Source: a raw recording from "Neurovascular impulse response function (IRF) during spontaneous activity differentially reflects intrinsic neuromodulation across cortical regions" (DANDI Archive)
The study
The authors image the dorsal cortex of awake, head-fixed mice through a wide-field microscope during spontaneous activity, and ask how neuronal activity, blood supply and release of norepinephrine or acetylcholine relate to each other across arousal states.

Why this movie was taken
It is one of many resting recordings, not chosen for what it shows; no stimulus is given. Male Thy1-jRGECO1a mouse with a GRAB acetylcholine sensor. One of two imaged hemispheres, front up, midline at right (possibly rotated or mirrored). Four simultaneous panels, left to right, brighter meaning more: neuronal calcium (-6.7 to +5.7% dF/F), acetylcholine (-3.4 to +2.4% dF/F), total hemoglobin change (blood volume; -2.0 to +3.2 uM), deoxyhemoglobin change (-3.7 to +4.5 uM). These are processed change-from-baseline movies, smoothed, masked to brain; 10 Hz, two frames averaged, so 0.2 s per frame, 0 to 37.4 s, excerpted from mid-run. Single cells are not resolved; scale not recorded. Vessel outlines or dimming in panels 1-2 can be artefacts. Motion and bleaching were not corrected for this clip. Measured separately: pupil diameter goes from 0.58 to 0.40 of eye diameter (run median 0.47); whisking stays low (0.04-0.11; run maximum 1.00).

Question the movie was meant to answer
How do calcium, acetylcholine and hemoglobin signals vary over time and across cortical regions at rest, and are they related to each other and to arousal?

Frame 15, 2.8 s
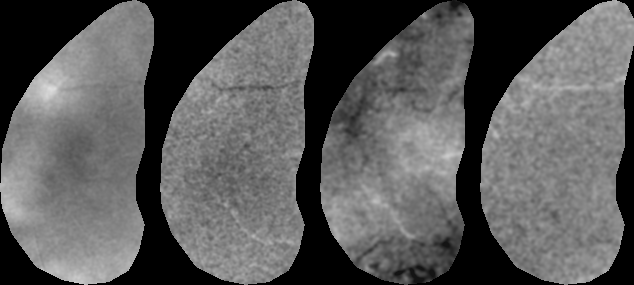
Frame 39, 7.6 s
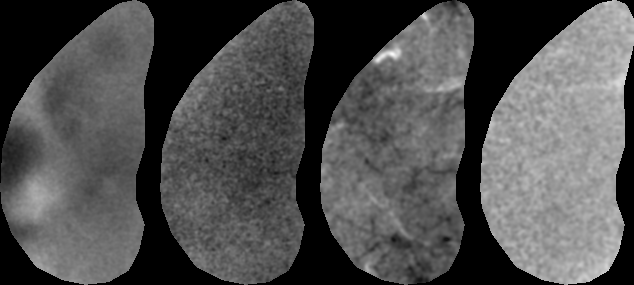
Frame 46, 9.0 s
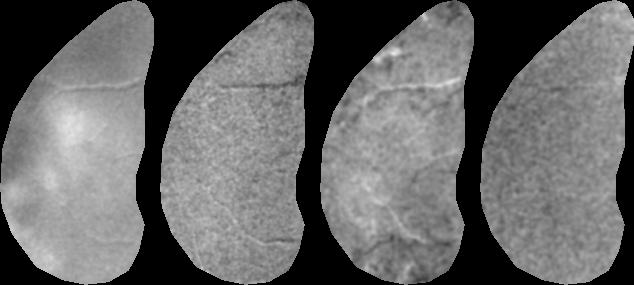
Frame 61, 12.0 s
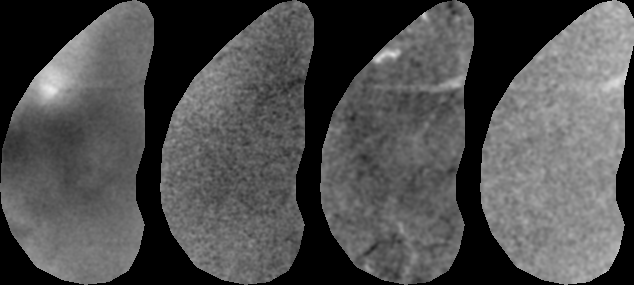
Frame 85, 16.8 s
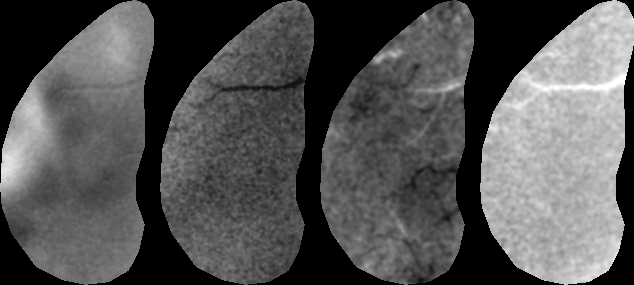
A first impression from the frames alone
Different tributaries of one vein clear in different washouts, so each washout may carry a venous signature of the territory that received inflow. Seen: at 1.0 s the medial tributary and the midline half of the vein lose deoxyhemoglobin most, while blood volume surges in central and medial cortex. At 9.6, 16.0, 27.6 and 36.2 s the lateral Y-shaped branches clear instead and the medial tributary hardly shows. At 19.2 s the lower lateral branch clears while lateral blood volume is raised. At 26.6 s the upper lateral branch clears most strongly, after anterolateral volume rose. At 23.4 s the upper branch is still deoxygenated while the region of the lower branch is already dark. The notes describe only a lateral-to-midline order. Established: veins carry the mixed oxygenation of the tissue they drain. Inference: washouts that look global in the parenchyma have different source territories, and the vein tree separates them better than the noisy tissue signal does. Flow direction and anatomy are inferred.

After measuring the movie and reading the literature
Cortical vein branches track nearby tissue's blood inflow
In one resting mouse, branches of a brain-surface vein cleared oxygen-poor blood to different degrees in eight successive washouts, and the differences followed how much extra blood nearby cortex had just received, as expected if each branch drains its own neighbourhood.

What could not be tested comes first: flow direction, vessel identity and unsmoothed raw reflectance are unavailable, so drainage is inferred. A control for tissue light leaking into vein pixels weakened the effect without abolishing it.

Surface veins collect blood from tissue around them, so a region that receives extra fresh blood should dilute deoxyhemoglobin most in its own branch. In this mouse the two lateral branches and the medial tributary of one anterior vein do change relative depth between washouts: medial at 1.2 s, both lateral at 9.7 and 36.2 s, lower lateral at 19.6 s, upper lateral at 26.7 s. Between-branch correlations fall below noise ceilings and no constant lag restores them, excluding simple vessel-size scaling or a fixed delay. The medial pattern at 1.0 s is, however, the tail of a washout that cleared all branches at 0.6 s.

The differences follow nearby blood volume. Comparing upper lateral with medial, the branch that clears more is the one whose territory gained more blood 0.4 s earlier in 7 of 8 washouts (Spearman -0.90); lower lateral versus medial, 6 of 8; upper versus lower lateral, 7 of 8 but weaker; medial versus posterior, 4 of 8, so these two are not resolved. The deepest branch matches the largest territory response in 5 of 8. Along the stem, medial weight grows and upper lateral weight shrinks towards the midline, as converging streams would give, though the change begins slightly before the visible junction.

Automatic veins show a local match in this movie and 4 of 5 others. In six movies together, 62 of 69 segments match their own surroundings better than the median of other territories, but only 30 of 69 match them best. The fifth movie, with overlay lines, fails. In the same-mouse run, hand-traced results depend largely on one medial surge.

Against the wider reading: tissue averages separate territories more reliably than veins, so the washouts are not truly global in tissue and veins are not the better readout. Holding local tissue deoxyhemoglobin fixed reduces the vein-to-blood-volume correlation from about -0.7 to about -0.33, as drainage predicts but optical blur does too. Calcium relates only weakly.

The record does not mention tributaries; the full paper was not found. The nearest opened paper separates whisker-region and midline draining veins during locomotion. What remains is an event-by-event resting case of established venous drainage: well supported as a pattern in the movies counted, unproven as mechanism, and modest in novelty.

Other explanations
1. Light scatter, smoothing or incomplete flank subtraction passing local tissue deoxyhemoglobin into vein pixels (about 15% as main cause): for, the partial-correlation drop, and the match is stronger for tissue deoxyhemoglobin than for blood volume (event Spearman 0.90-0.95 for lateral pairs); against, residual partial r is still negative in all 4 branches and in 59 of 69 automatic segments, territories begin 11 px away, and the stem composition changes along one vessel.
2. Fixed-ratio global washout (<5%): ratios reverse between events and fall below noise ceilings.
3. Fixed lateral-to-midline delay (about 5% as sole cause): best lags 0-0.2 s do not restore correlation; but lateral branches do recover first in event 1.
4. Image shift or focus (<5%): profiles at UL, LL, MT are centred; antisymmetric part relates little to contrast at LL, MT (r 0.03, 0.05), but r -0.45 at UL, -0.47 at the stem and 0.76 at PV, whose path is off-centre.
5. Shared noise of the two hemoglobin maps: peak at 0.4-0.6 s lag and spatial separation argue against.

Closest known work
Nearest opened: PMC11931294 (passages). Same: awake mice, optical imaging, whisker-region pial vein and large midline draining vein have different time courses. Differs: locomotion-triggered total hemoglobin with an early draining-vein decrease read as space saving; returned passages do not compare tributaries or territories. Left as new: event-by-event differences between tributaries of one vein at rest, matched to nearby blood volume.
PMC7289453 (passage): evoked oxygenation dip reaches venules after arterioles and capillaries; evoked, one site.
PMC9110749 (passages): single-vessel venous saturation under systemic challenge.
Not opened beyond the opening: PMC7906791 (slow single-vessel fMRI oscillations); PMC12320002 (draining-vein bias). That veins carry the mixed oxygenation of drained tissue is established knowledge.

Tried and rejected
Absolute vein traces set aside because they include tissue signal (r 0.74-0.99 between all vessels). First PV path missed the vein and was redrawn. UL-LL and MT-PV split-length reliability is low (0.21, -0.04). Same-mouse run: hand-traced match -0.63 at 0.4 s overall but -0.19 (p 0.049) after 15 s, with lags of 0 and 0.2 s not significant; automatic segments there give -0.27, p 0.011, without the peak 5 s. 16124008 did not reach significance by circular shift, though a territory-shuffling test gave p 0.016. One script failed and was rerun; the last search was refused.
Processing: inputs are change-from-baseline maps, smoothed (1.5 px), two frames averaged, clipped for display. Frame averaging cannot create branch-specific ratios; smoothing and wide-field projection mix vein and tissue light and could contribute to the local match (rival 1); clipping affects event 1 only slightly (0.6-0.8 s) and its removal does not change the result. A 37 s excerpt has only 8 washouts, picked by eye from the vein traces.

